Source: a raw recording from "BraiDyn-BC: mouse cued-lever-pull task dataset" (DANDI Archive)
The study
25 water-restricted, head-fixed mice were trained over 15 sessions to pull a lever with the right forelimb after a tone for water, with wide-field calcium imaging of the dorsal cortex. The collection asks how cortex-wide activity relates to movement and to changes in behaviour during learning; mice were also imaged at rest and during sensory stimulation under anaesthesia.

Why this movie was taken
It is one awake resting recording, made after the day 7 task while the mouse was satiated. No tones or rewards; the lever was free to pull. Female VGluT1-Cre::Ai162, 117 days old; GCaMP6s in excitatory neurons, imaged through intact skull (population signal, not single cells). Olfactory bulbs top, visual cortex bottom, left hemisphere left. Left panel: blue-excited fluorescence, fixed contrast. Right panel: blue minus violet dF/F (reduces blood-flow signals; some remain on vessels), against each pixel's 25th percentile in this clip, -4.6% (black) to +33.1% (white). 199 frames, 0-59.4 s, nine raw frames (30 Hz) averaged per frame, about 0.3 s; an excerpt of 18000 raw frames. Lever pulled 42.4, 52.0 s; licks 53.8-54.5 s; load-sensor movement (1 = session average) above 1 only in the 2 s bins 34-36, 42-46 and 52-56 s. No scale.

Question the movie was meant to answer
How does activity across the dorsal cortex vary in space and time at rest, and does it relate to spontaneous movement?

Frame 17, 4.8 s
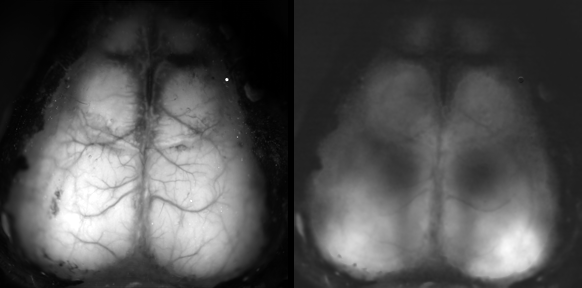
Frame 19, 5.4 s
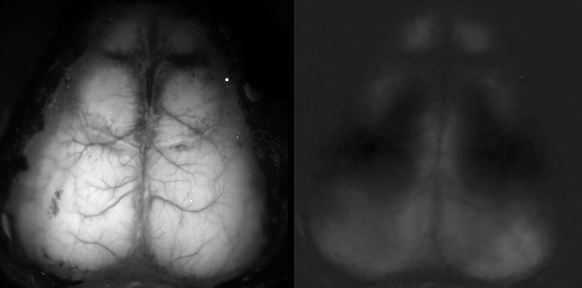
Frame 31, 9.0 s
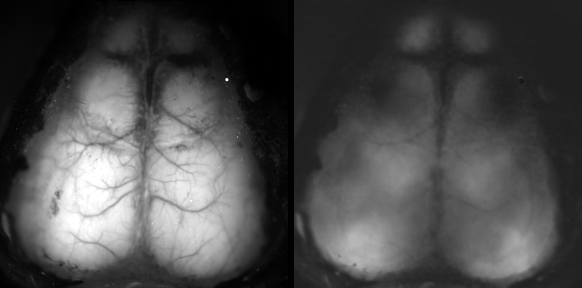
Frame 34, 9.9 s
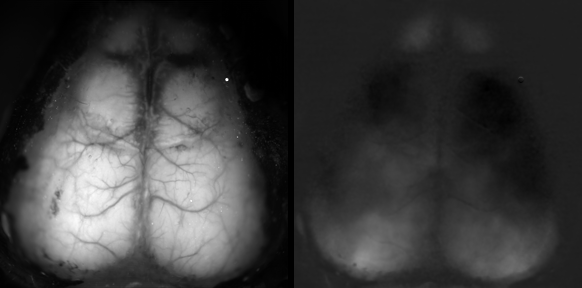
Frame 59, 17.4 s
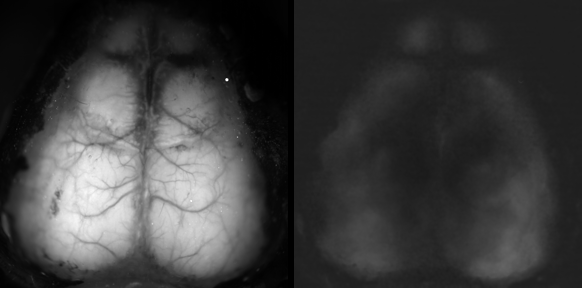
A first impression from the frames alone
Two classes of strong burst share visual cortex but have opposite medial somatosensory sign and different bulb and frontal partners. Seen: at 3.3, 16.8, 24.9 and 37.2 s visual cortex bursts with frontal or lateral cortex while the medial somatosensory patches are a relative hole and the bulbs stay quiet. At 9.0, 22.8, 52.5 and 55.8 s visual cortex bursts with those patches bright and the bulbs raised, while anterolateral frontal cortex is low. The first class lasts a few samples; the second can be sustained and tends to fall in bins with more movement. The 4.8 s burst (medial hole, some bulb signal) looks intermediate. Inference: visual cortex may be shared by two separately triggered events, an internally generated or sensory-like volley passing from visual to frontal cortex and a movement/arousal state, with the medial patch and bulbs telling them apart. Averaging all bursts, or correlating each area with movement, would mix them.

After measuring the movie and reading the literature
Visual bursts recruit body areas when mice move
In one minute of rest from one mouse, 8 of 14 visual-cortex bursts barely involved the body-sensing patches and 6 did, graded with body movement and olfactory-bulb signal; two separate kinds of burst could not be shown, and the rule for brief bursts failed in both other resting mice.

The tests that could have shown two kinds of event came out against it or cannot be run. The medial/visual ratio has no significant gap at five thresholds, and mixture tests fail except for frontal amplitude, uncorrected. The decisive test, all 18000 raw frames with face and pupil video, was not available.

What is seen: in one minute from one mouse, 8 of 14 visual bursts had little medial somatosensory activity and 6 had much, at similar visual amplitude. The ratio rose with body movement (rho 0.81) and bulb signal (0.73), more weakly with duration (0.57). It also rose through the clip (0.69). The first reader's contrast between frames is real, but the medial patch is under-recruited, not of opposite sign: 0 of 8 peaks lie below baseline. Two brief bursts (35.1, 52.5 s) have the movement-like pattern, and frontal activity can follow, match or precede the visual peak.

Repetition is partial. The brief-hole rule holds for 7 of 9 brief bursts here but 3 of 8 and 1 of 7 in the other resting mice. Visual, medial and bulb signals are all high in 11 of 13 movement bins at rest, yet adding low frontal activity leaves 5 of 13; one bin shows a brief frontal-medial flash instead. Medial cortex follows movement in 6 of 6 movies (r 0.81-0.84); visual and bulb correlations weaken in task, where frontal cortex joins the movement response.

The best reading is a graded change of state: brief, variable flashes at rest and joint medial, visual and bulb activity with movement. Brief peaks are commoner in the three resting clips than the three task clips under absolute and scale-free thresholds, but training day, mouse and satiety differ. Arousal, body part and trigger are inferred. Aberrant GCaMP-line flashes remain a minority rival.

Processing: averaging nine frames limits widths and lags to 0.3 s and could blur distinct events into a continuum. The clip's own 25th-percentile baseline sets zero, so 'above baseline' depends on the excerpt. A one-minute excerpt confounds time and movement. Skull blur may add light to the medial patch. Blue-only fluorescence gives the same ordering, so subtraction did not create it.

The nearest opened paper, PMC10592480, already reports hindpaw and initial visual activation with minimal anterolateral frontal activation in locomotion, and strong frontal and visual fluctuation at rest; PMC11209646 ties medial somatosensory cortex to pupil. What is left is sorting equal-sized visual bursts by medial and bulb recruitment, seen in one clip: a caution for averaging, not a new event class.

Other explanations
Two discrete, separately triggered event types: ~10%. For: 8 low vs 6 high, equal visual amplitude. Against: no gap or mixture test supports it; no fixed lag, partner or duration; 2 of 2 other resting mice fail the brief-hole rule. Decisive test, not runnable here: 18000 frames at 30 Hz with video and pupil.
Slow change through the clip rather than movement: ~15%. Ratio vs time rho 0.69, vs movement 0.81; movement also rises late, so one minute cannot separate them fully. For movement: 9.3 and 23.1 s are early high-ratio events.
GCaMP-line aberrant flashes as the brief events: ~10%. Similar flashes are known in some lines (PMC5604087). Against: variable maps, few in task. Width not measurable at 0.3 s.
Blood-flow correction or display artefact: ~3%; blue-only data agree.
Scattered light giving the small positive medial signal in low-ratio events: ~30%, not tested; it would affect the sign statement, not the ordering.
Not mutually exclusive; they do not sum to 1.

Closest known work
Nearest, opened: PMC10592480, GCaMP wide-field in awake mice: locomotion activates hindpaw and initially visual cortex with 'only minimal net activation of anterior lateral frontal regions'; rest has strong frontal, lateral somatosensory and visual fluctuation, and frontal variance falls in locomotion. Same: most of the state contrast. Different: locomotion, not head-fixed small movements; no bulb in the passages read; no sorting of visual bursts. Left as new: only that equal-sized visual bursts in one clip differ in medial and bulb recruitment, 8 vs 6.
PMC11209646 (opened passages): voltage follows pupil most in medial somatosensory cortex, zero on average in lateral motor cortex. Same areas; not event-based.
PMC12307678 (opened): bulb and visual cortex match pupil in one task session.
PMC5604087 (opened passages): epileptiform flashes in some GCaMP6 lines; Ai162 not in the table passages read.
PMC13738511 (opened a 2,031-character record): no match for this dataset's name.
PMC10120783: not opened, abstract only.

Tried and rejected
Rejected: absolute sign inversion (0 of 8); discrete clusters (mixture and gap tests, five thresholds); consistent visual-to-frontal lag; brief-hole rule in other mice (3/8, 1/7); frontal-low rule in movement bins (5/13); violet-correction artefact; ROI placement artefact. Withdrawn from my first report: 'low and unusually steady frontal cortex' as a repeat in all resting movies, medial amplitude rising with movement within class B (that range had omitted 35.1 s), and 'strongest movement window' as sufficient evidence of repetition.
Limits: other-movie ROIs placed by eye; several thresholds and ROIs tried without multiplicity correction; movement known only as 2 s means; circular-shift p cannot fall below about 0.03; peaks treated as independent.

